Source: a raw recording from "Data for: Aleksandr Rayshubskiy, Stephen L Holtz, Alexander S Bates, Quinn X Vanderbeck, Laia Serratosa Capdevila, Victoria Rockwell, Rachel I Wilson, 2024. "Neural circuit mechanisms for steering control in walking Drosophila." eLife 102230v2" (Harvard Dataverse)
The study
The authors examine the neural circuits that control steering in walking Drosophila. This part of the deposit is volumetric two-photon calcium imaging of the central complex in living flies, inferred to be tethered on a ball.

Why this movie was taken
It is one of 177 trials of 60.5 s from four experimental and four control flies, not chosen for its content. This is an experimental fly. File labels suggest GCaMP6f in E-PG compass neurons and the ATP-gated channel P2X2 in P-EN1 neurons, with pump puffs (presumably ATP) meant to activate P-EN1; controls lack the P-EN1 driver. All of this is inferred. Top: green, inferred GCaMP6f; magenta, red detector, source unknown. Bottom: green dF/F of the same field, black-red-yellow-white for 0 to 2.6, baseline each pixel's 20th percentile. Inferred puffs at 16.2, 29.1, 44.6 and 59.3 s (unlabelled rig channel). 250 frames, 0.2421 s each; each averages 3 volumes of 16 planes, so depths overlap. Smoothed, no motion correction: brain movement can change dF/F. Neuropil not named, may extend out of the field; orientation and scale unknown. Walking not shown.

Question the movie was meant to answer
Does the green signal change over the trial, where, and does any change relate in time to the inferred puffs?

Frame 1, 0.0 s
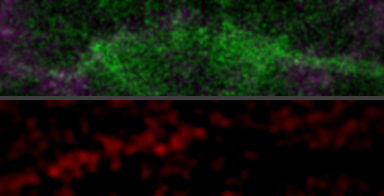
The imaged cells are probably E-PG compass neurons, whose GCaMP6f signal reports calcium and so, indirectly, spiking. In other work, E-PGs hold a single bump of activity around the ellipsoid body that tracks heading, and they relay it to the two halves of the protocerebral bridge (PMC5440168). P-EN neurons carry bridge activity back to the ellipsoid body with a small angular offset, so when the fly turns, stronger P-EN drive on one side pushes the bump round. Here P-EN1 presumably carries P2X2, a mammalian ATP-gated channel, so a puff of ATP should depolarize those cells directly and shift the E-PG bump through the circuit; the first inferred puff comes at 16.2 s.

For now the network is unperturbed and only weakly active. GCaMP6f labels an arched neuropil curving round a dimmer middle, with a thin lateral extension. That fits the ellipsoid body ring seen obliquely and cut off by the field, with the dim centre as its hollow, better than the bridge. Its resting brightness mixes expression, depth and calcium. The dF/F is low throughout, with a modest, patchy band running from one side to the midline while the bright opposite flank sits near baseline. This could be weak spontaneous E-PG activity, but a small brain displacement could produce a similar band, and one frame cannot separate them.

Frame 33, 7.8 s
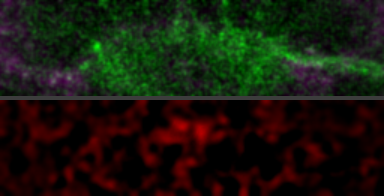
The compass neurons fire in brief, local bursts before any inferred puff, so this activity belongs to the intact circuit rather than to P2X2. At 1.2 s GCaMP6f rises sharply at the midline crest of the arch, to a dF/F of roughly 1.5, and is nearly gone by 2.4 to 2.7 s. A second, weaker rise lasts from about 5.6 to 7.3 s: a faint signal appears on the shoulder, between the crest and the flank with the lateral process, and then settles at the crest at about 1. It is fading at 7.8 s. The brain slides sideways slightly at about 0.7 to 1.0 s but is almost back by 1.2 s, while the crest stays bright for another second, so the burst is calcium rather than movement.

Overlapping groups of crest E-PGs were recruited twice, probably as a heading bump strengthened, and the second time perhaps as it drifted in from a neighbouring sector. Walking is not shown. A single midline peak without a partner again fits part of the ellipsoid body ring, though a cropped field could hide a second peak.

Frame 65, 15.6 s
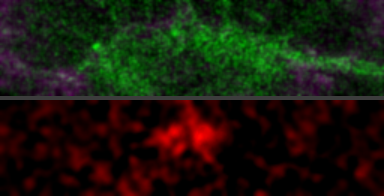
The same midline E-PGs fire again, more strongly, still before the first inferred puff, and this time the bump visibly travels into them. After a brief crest burst of about 1.3 at 8.3 s and a quiet moment at 9.0 s, GCaMP6f rises first on the shoulder, between the crest and the flank with the lateral process, to about 1.2 at 10.0 s. By 10.4 s the shoulder has dropped out and the crest has surged to about 2. It stays high until 11.7 s, with a weaker rise reaching past the midline toward the opposite flank, and has mostly collapsed by 12.1 s. A further crest rise peaks near 1.8 at 14.5 s and sinks, unevenly, to about 0.9 by 15.6 s. The rest of the brain holds still, so these are calcium changes.

The shift from shoulder to crest in about half a second is what a bump rotating through neighbouring sectors should do, probably as the fly turned; afterwards it mainly rises and falls in place, perhaps with walking. These swings set the comparison for the puff: crest E-PGs are already active shortly before it, so another crest rise would not by itself show P-EN1 drive. The flank beside the lateral process has stayed near baseline so far.

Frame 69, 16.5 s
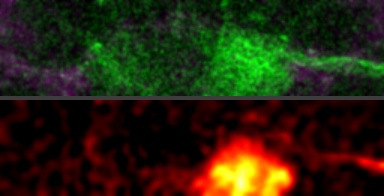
E-PG activity leaves the crest and erupts on the flank beside the lateral process within about half a second, close to the first inferred puff at 16.2 s. The crest rise is weak by 16.0 s. At 16.3 s GCaMP6f rises modestly from the crest onto the shoulder, and at 16.5 s the flank, silent until now, reaches a dF/F of roughly 2.4, stronger than any earlier burst, while the crest is at baseline.

This is what ATP-driven P-EN1 cells could do: excite a new set of E-PGs while the circuit's recurrent inhibition, proposed in other work (PMC5440168), silences the old bump. The faint shoulder signal at 16.3 s may be the bump in passage. The active patch runs to the field edge, so its full extent is hidden. A spontaneous turn could also move the bump, and one event cannot exclude it.

The lateral process looks thinner and sharper because a strand along its upper edge brightens with the flank while its lower part does not. That strand probably carries neurites of the newly active E-PGs, perhaps toward the gall, a known E-PG target (PMC5440168). The surrounding tissue does not shift, so displacement does not explain the flank.

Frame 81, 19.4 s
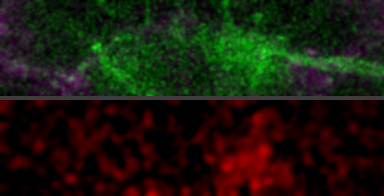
The newly recruited flank E-PGs reach a peak and then fall nearly silent within about 2 s of the inferred puff. GCaMP6f passes the top of the dF/F scale by 17.0 s and stays strong at 17.5 s, more toward the field edge, then drops to about 1 at 18.0 s and is weak at 18.5 s. A weaker band spreads along the field edge toward the opposite flank, so the active sector is wide or continues outside the field. The crest and the visible upper part of the opposite flank remain low throughout, so this is not a global rise.

The upper strand of the lateral process and a few beads near its base rise and fall with the flank, while the lower strand stays flat. They are probably neurites of the active cells. A faint strand on the far side of the neuropil brightens too, perhaps from E-PGs of the same sector that project to the other side.

The same flank rises again at 19.0 s, to about 1.6, and is weak by 19.4 s, while the crest stays quiet. A displaced bump may persist here after brief P-EN1 drive, fluctuating in strength, but lingering ATP or a spontaneous turn could also explain the rebound.

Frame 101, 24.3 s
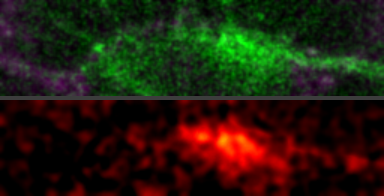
The E-PGs fall back to weak activity and then burst again, and the bump climbs from the flank recruited around the puff toward the old crest. GCaMP6f is near baseline at 20.2 s, rises to a dF/F of about 0.9 on the shoulder at 21.1 s, and is weak by 21.9 s. A faint patch remains on the flank at 22.6 and 23.6 s. It then moves up step by step: about 1.0 on the upper flank at 23.8 s, 1.2 on the shoulder at 24.1 s, and 1.5 at 24.3 s with the leading edge reaching the crest.

A passage through successive neighbours is what a bump rotating in a ring circuit should show. The displaced bump therefore seems to have lingered weakly near the flank and is now being carried back. At 8 s after the inferred puff, with none in between, ordinary turning or renewed walking explains this more easily than direct P-EN1 drive.

The raw shoulder brightens too, favouring calcium. The brain slides sideways slightly at about 24.3 s, but by far less than the bump travels.

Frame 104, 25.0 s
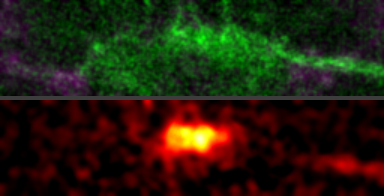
The E-PG bump slides from the shoulder back onto the crest in about 0.7 s, strengthening and narrowing as it goes. At 24.5 s GCaMP6f spans shoulder and crest in one broad band near 1.5; by 24.8 s the crest leads at about 2. At 25.0 s a compact crest patch reaches roughly 2.4 while the shoulder is almost silent. This completes the clearest passage yet through neighbouring cells, as expected of a bump rotating in a ring circuit. The broad stage may partly be frame averaging and GCaMP6f decay.

No puff is inferred here, so the fly probably turned and its intact P-EN circuit carried the bump back to near its pre-puff position. Re-centring on a visual cue, if one was present, is another possibility.

The lateral process brightens distally along its lower strand as the crest takes over, whereas the upper strand had lit with the flank after the puff. The two strands probably hold neurites of E-PGs from different sectors, so the process reports which cells are active.

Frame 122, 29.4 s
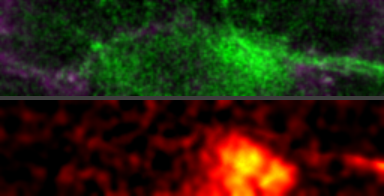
The E-PG bump leaves the crest for the flank beside the lateral process a second time, again close to an inferred puff (29.1 s). From 25.0 to 28.7 s it had held at the crest, settling slightly toward the opposite flank, with peak GCaMP6f dF/F fluctuating between roughly 1.4 and 2.4, so heading was probably fairly steady. The crest is still active at 29.2 s, near 1.4; one frame later, at 29.4 s, it is near baseline and the flank reaches about 1.9, also brightening strongly in the raw signal.

The same destination after two puffs strengthens the case for P-EN1 drive, with ring inhibition probably silencing the old bump. The switch is complete within about a quarter of a second, with hardly any signal on the shoulder first, so the bump was either rebuilt at the flank or swept there too fast to resolve. The crest also dims faster than in its larger spontaneous fades, which fits an abrupt stop in spiking. Coincident turns, or a fly reacting to the puff itself, remain possible; only control flies can address the latter.

The lateral process carries distal signal before and after the switch, but in different strands: the lower with the crest, the upper with the flank. The tissue around them does not move at the puff.

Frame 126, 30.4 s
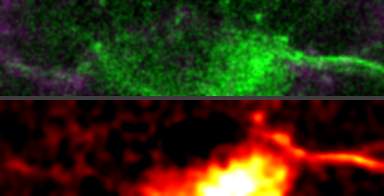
The flank E-PGs climb to full activity and the bump spreads further from the crest, toward cells at the field edge. GCaMP6f already touches the top of the dF/F scale at 29.6 s and exceeds it over much of the flank by 29.9 s, about 0.8 s after the inferred puff, close to the first puff's delay. It holds at 30.1 s and is receding by 30.4 s, first on the shoulder side, while a weaker band spreads along the edge toward the midline. The crest stays silent.

This progression fits P-EN1 drive pushing the bump onward around a ring, with inhibition silencing cells behind it; it would equally fit recruitment of a broad sector whose centre lies near or beyond the field edge. A continuing turn would look similar.

The upper strand of the lateral process and the beads near its base light up too, as after the first puff, and are probably neurites of the active cells. The brain holds its position, so neither the spread toward the edge nor the crest's darkness comes from displacement. The crest dips slightly below its resting level, as the shoulder did when the crest was active before any puff, which fits inhibition by whichever sector is winning.

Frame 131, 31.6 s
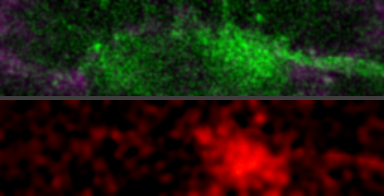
The flank E-PGs wind down about 2.5 s after the inferred puff, and activity retreats from the field edge into the middle of the flank. GCaMP6f still nears the top of the scale at the edge at 30.6 s, while the weaker band toward the midline is fading. By 31.1 s the peak, near 2, lies higher in the flank, and by 31.6 s only a diffuse patch of about 0.9 remains. The crest has not revived.

My suggestion that the bump was being pushed onward around the ring is therefore weakened: the excursion was brief and partly reversed. P-EN1 drive probably wanes as ATP clears or P2X2 closes, leaving a weak bump near its displaced position, much as after the first puff; a pause in walking could also weaken it.

The lateral process looks broader again because its bright upper strand fades along with the flank. The tissue stays in place, so the retreat from the edge is a real change in which cells are active.

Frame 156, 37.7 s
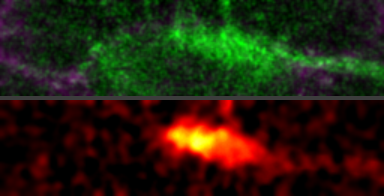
The E-PG bump works its way back from the puff-displaced flank toward the crest in two sweeps. The flank first pulses to a GCaMP6f dF/F of about 1.4 at 32.1 to 32.3 s, sinks to about 1.1 at 32.6 s, and by 33.5 s only cells at the field edge remain active. Activity then runs up through the flank and shoulder, at about 1.3 at 34.0 s, to the border of the crest by 34.5 s, and fades there by 35.7 s. From 36.7 s it rebuilds across shoulder and flank near 1.3, and by 37.7 s a band peaking near 2.2 runs from the crest into the shoulder, also bright in the raw signal.

Both sweeps pass through neighbouring sectors, unlike the near-instant switch at the puff, so they look like rotation by the intact circuit. The bump also returned about 8 s after the first puff, so P-EN1 drive probably displaces it only temporarily. A visual cue or the fly's own turning could then restore it, and the weak phases may reflect pauses in walking. Some activity may lie outside the field. The thin process above the shoulder brightens with the shoulder and is probably a neurite of its cells.

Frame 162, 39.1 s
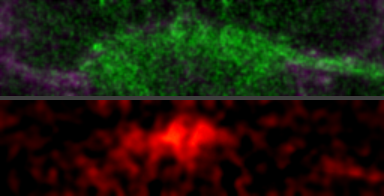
The E-PG bump completes its return to the crest, then weakens there. GCaMP6f peaks at a dF/F of about 2.4 at 37.9 s across the crest and near shoulder. Over the next second the shoulder cells drop out first, leaving a crest-centred patch of about 1.7 at 38.9 s that falls to about 1.2 by 39.1 s. From 38.4 s, a weak rise also reaches toward the opposite flank, so the centre of activity probably shifts that way slightly, as it did before the second puff.

With no puff inferred here, the intact ring circuit has probably brought the bump back to its usual place, about 9 s after the second puff. The fade resembles earlier strengthening and weakening at the crest, perhaps as walking slows. GCaMP6f's own decay smooths it, so spiking probably fell sooner.

The distal lateral process brightens in its lower strand, which follows the crest cells, so its rise while the shoulder declines is expected. The crest and shoulder also dim in the raw signal, which favours falling calcium.

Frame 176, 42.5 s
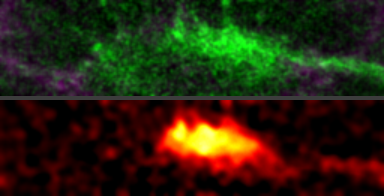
The crest E-PGs fall nearly silent over about 2 s, then erupt with their shoulder neighbours in roughly half a second. GCaMP6f briefly tightens to a compact crest spot of about 1.4 at 39.6 s and is weak by 40.3 s. A faint band spreads toward the flank at 40.8 s, and almost nothing stands out at 41.3 s. A small patch between crest and shoulder returns at 42.0 s, and by 42.5 s crest and shoulder reach about 2.4, brightening in the raw signal too.

The burst restarts near where the bump faded, so the circuit probably kept its heading through the quiet spell, perhaps as spiking too weak to detect here. In other work this heading signal persists while a fly stands still in darkness (PMC9477501). Renewed walking or turning could supply the drive; the burst's breadth may mean the bump is moving.

No puff is inferred for 13 s before this, so amplitude and speed alone do not identify P-EN1 drive; the jump to the lower flank is more distinctive. Distal signal in the lower strand of the lateral process again accompanies crest activity.

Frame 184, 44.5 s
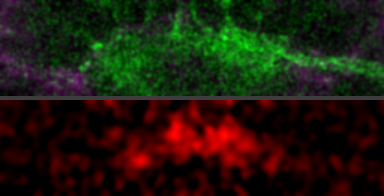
The E-PG bump narrows onto the crest, spreads partway back over the shoulder, and then collapses, so the third inferred puff (44.6 s) meets a circuit already going quiet. At 42.8 s the crest reaches the top of the GCaMP6f scale while the outer shoulder dims, which supports my guess that the broad burst was a moving bump. Between 43.2 and 43.7 s the peak eases to about 2 and shifts slightly toward the shoulder. By 44.5 s only patchy signal of about 0.9 remains across crest and shoulder.

The bump probably wavered around one heading before its drive dropped, perhaps as walking slowed. The steep final fall, within 0.8 s, suggests spiking dropped sharply, since GCaMP6f decay can only lag it. The decline starts before the puff, so P-EN1 drive did not begin it.

The flank beside the lateral process has not lit up; a surge there next would repeat the earlier responses. The thin process above the crest brightens and fades with the burst, probably as a neurite of the active cells.

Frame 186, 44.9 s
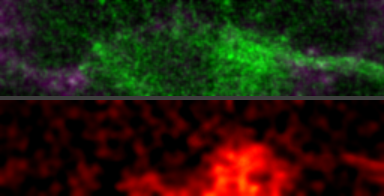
The flank E-PGs switch on again, about 0.3 s after the third inferred puff (44.6 s). At 44.7 s only a fading GCaMP6f remnant, below 1, remains near the crest. By 44.9 s the crest is at baseline, while the flank beside the lateral process reaches about 1.2 and runs into the field edge. All three puffs so far are followed by recruitment of this flank, making a chance turn less likely each time.

This time the crest bump had already collapsed, so P-EN1 drive probably does not need a strong bump to push: it may recruit this flank from a nearly quiet ring. That also means the crest's silence is weaker evidence for inhibition here. A reaction of the fly to the puff itself remains possible.

The lower flank brightens in the raw signal while the unresponsive side of the neuropil holds still, so this is calcium rather than displacement. The weaker band along the edge toward the opposite flank, seen after both earlier puffs, begins again and probably marks more of the same recruited sector.

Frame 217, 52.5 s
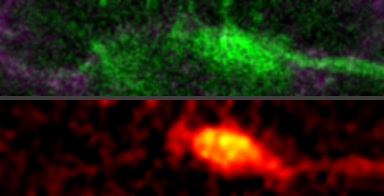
The flank E-PGs repeat the earlier sequence: a surge after the puff, a fade to near silence, then a rebuilt bump that travels back toward the crest. GCaMP6f reaches the top of the dF/F scale on the lower flank from 45.2 to 45.7 s, under 1 s after the third inferred puff and with the same timing as before, and is down to about 1.8 by 46.2 s. By 47.4 s a weaker patch lies higher in the flank, and by 48.6 s little remains. The lower flank stirs weakly, near 1, from about 49 to 51 s. At 51.8 s flank and shoulder surge to about 2, and the peak moves up the shoulder to reach toward the crest at 52.5 s, brightening in the raw signal too.

All three excursions reverse, with strong activity back near shoulder or crest about 8 s after each puff. P-EN1 drive therefore probably displaces the bump without lastingly resetting its heading; a visual cue, or renewed walking, may restore it. The return again passes through neighbouring sectors over roughly a second, whereas the puff's switch took about a quarter of a second.

The upper strand of the lateral process and beads at its base brighten with the surge, as neurites of the active cells should.

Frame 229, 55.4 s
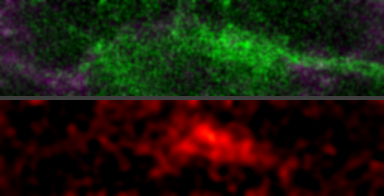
The E-PG bump completes its return from the puff-displaced flank and then weakens roughly in place, pulsing on the way down. At 53.0 s the lower flank and outer shoulder have dropped out, and GCaMP6f concentrates where the crest meets the shoulder, at a dF/F of about 2.2. It falls to roughly 1.4 to 1.6 by 53.5 s, rebounds to about 2.1 at nearly the same place at 53.9 s, and sinks to about 1.2 by 54.9 s. A small spot flickers to 1.7 at 55.2 s and is back near 1.1 at 55.4 s.

This third return, again about 8 to 9 s after a puff, supports a temporary displacement: heading probably reverts through a visual cue or the fly's own turning. The dips and rebounds change the bump's strength more than its position, though the shoulder takes a larger share after 53.9 s, perhaps as walking varies. The lateral process stays fairly steady in the raw signal while the shoulder dims and brightens, favouring calcium.

The ring is thus weakly active near the crest about 4 s before the last inferred puff.

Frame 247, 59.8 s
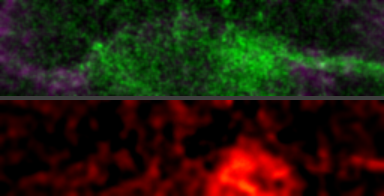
The E-PG bump jumps to the flank beside the lateral process for the fourth time, again close to an inferred puff (59.3 s). Before it, the bump pulses twice: GCaMP6f dF/F reaches roughly 1.5 on the shoulder at 56.1 s, nearly vanishes around 57 s, then returns on shoulder and crest at about 1.6 by 58.3 s. From there it slides onto the crest: by 59.0 s the outer shoulder drops out, and at 59.5 s a compact crest spot reaches about 1.8. One frame later, at 59.8 s, the crest is at baseline and the lower flank reaches about 1.3, running into the field edge.

The bump was heading away from this flank until the puff, so the reversal is hard to explain as a continuing turn. Four puffs with one destination make P-EN1 drive the likeliest cause, though control flies must exclude a reaction to the puff itself.

The thin process above brightens with both pulses but less with the crest-only band, so it probably belongs to shoulder cells. The upper strand of the lateral process begins to brighten with the flank, as after each earlier puff. Too little of the trial remains to show a return.

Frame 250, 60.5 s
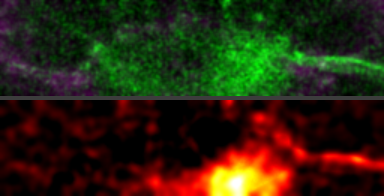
The flank E-PGs climb to full activity after the fourth inferred puff, and the recording ends with the bump still displaced. GCaMP6f reaches the top of the dF/F scale at the field edge by 60.0 s, spreads over more of the flank at 60.3 s and shrinks slightly by 60.5 s, while the crest stays silent. This peak, within about 1 s of the puff, matches all three earlier ones; ATP spread, synaptic relay and slow GCaMP6f rise probably all contribute to the delay. The last two surges are weaker over the flank than the first two.

A weaker band again runs along the edge toward the opposite flank, so active cells probably continue outside the field.

The upper strand of the lateral process and nearby beads keep brightening as the flank eases, a slight lag also seen after the third puff; they are probably neurites of the active cells. The flank also brightens in the raw signal, and the rest of the tissue holds still within a fraction of the response's size, favouring calcium.

Across the trial, spontaneous bursts favour crest and shoulder, whereas each puff is followed by lower-flank activity. That supports P-EN1 drive moving the bump, pending controls and walking data.

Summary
The labelled cells are probably E-PG compass neurons in the ellipsoid body, whose GCaMP6f signal marks an activity bump. In other work, P-EN neurons rotate this bump when the fly turns (PMC5440168); here P2X2 presumably makes P-EN1 sensitive to ATP.

Before any inferred puff, E-PGs at the crest of the arch burst and faded (1.2, 6.6, 8.3, 10.4, 14.5 s), once clearly after the bump moved in from the shoulder (10.0 to 10.4 s). Close to each inferred puff, activity switched to the flank beside the lateral process: 16.5–17.5, 29.4–30.6, 44.9–46 and 59.8–60.5 s. The crest was near baseline by then, but before the third puff it was already collapsing. The flank weakened within about 2–4 s after the first three puffs. The bump then returned to shoulder and crest about 8–9 s after each (24.3–25.0, 37.7–37.9, 52.5–53.0 s), sweeping through neighbouring sectors. The fourth excursion was unfinished at the end.

P-EN1 drive probably displaced the bump briefly, and turning, a visual cue or the intact circuit then restored it.

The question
Yes, the green signal changes: it fluctuates at crest and shoulder and surges on the flank beside the lateral process. The strong flank surges are time-locked to all four inferred puffs, each appearing within about 0.2–0.5 s and peaking about 0.7 s after the puff at 1.9 to 2.7 times above baseline. The flank stayed near baseline before the first puff, and outside the 2 s after puffs it never exceeded about 0.95 (51.8 s). Each switch took about one frame (0.24 s), against roughly 0.5–1 s for the return sweeps. Crest and shoulder bursts also occur without puffs, and weaker flank rises outlast them (19.0, 50.1 s).

Brain movement does not explain this: unresponsive tissue stayed almost still at the puffs. The lateral process only seemed to sharpen, because its upper strand follows the flank cells and its lower strand the crest cells.

The movie answers where and when clearly, but cause only partly. In another trial of this fly and one of fly 19, puffs likewise drove one repeated site. In single trials of two control flies there was no consistent response, though one control bump moved freely. That argues against a general reaction to the puff. Puff times, ATP and genotype remain inferred, and walking is missing.

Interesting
1. The flank was recruited whether the crest was active (29.2 s) or nearly quiet (44.7 s). P-EN1 drive may seed a bump at a fixed site, perhaps set by where the ATP lands, rather than add a fixed rotation. Moderately sure; the other trial of this fly reached a similar site. Test: move the pipette along the bridge and puff at many starting bump positions.

2. The bump switched out in about one frame but swept back through its neighbours, reaching shoulder or crest about 8–9 s after three puffs. The compass may re-anchor to a cue, or the fly may turn back. The return is fairly sure, its cause uncertain. Test: repeat in darkness and with a rotated cue, tracking walking.

3. Crest activity nearly vanished, then restarted near the same place (about 41.3 to 42.5 s). Heading might persist as weak activity, or at unimaged depths, through quiet spells. Low confidence. Test: image the whole ring with a more sensitive indicator, or record E-PG voltage, during pauses in walking.

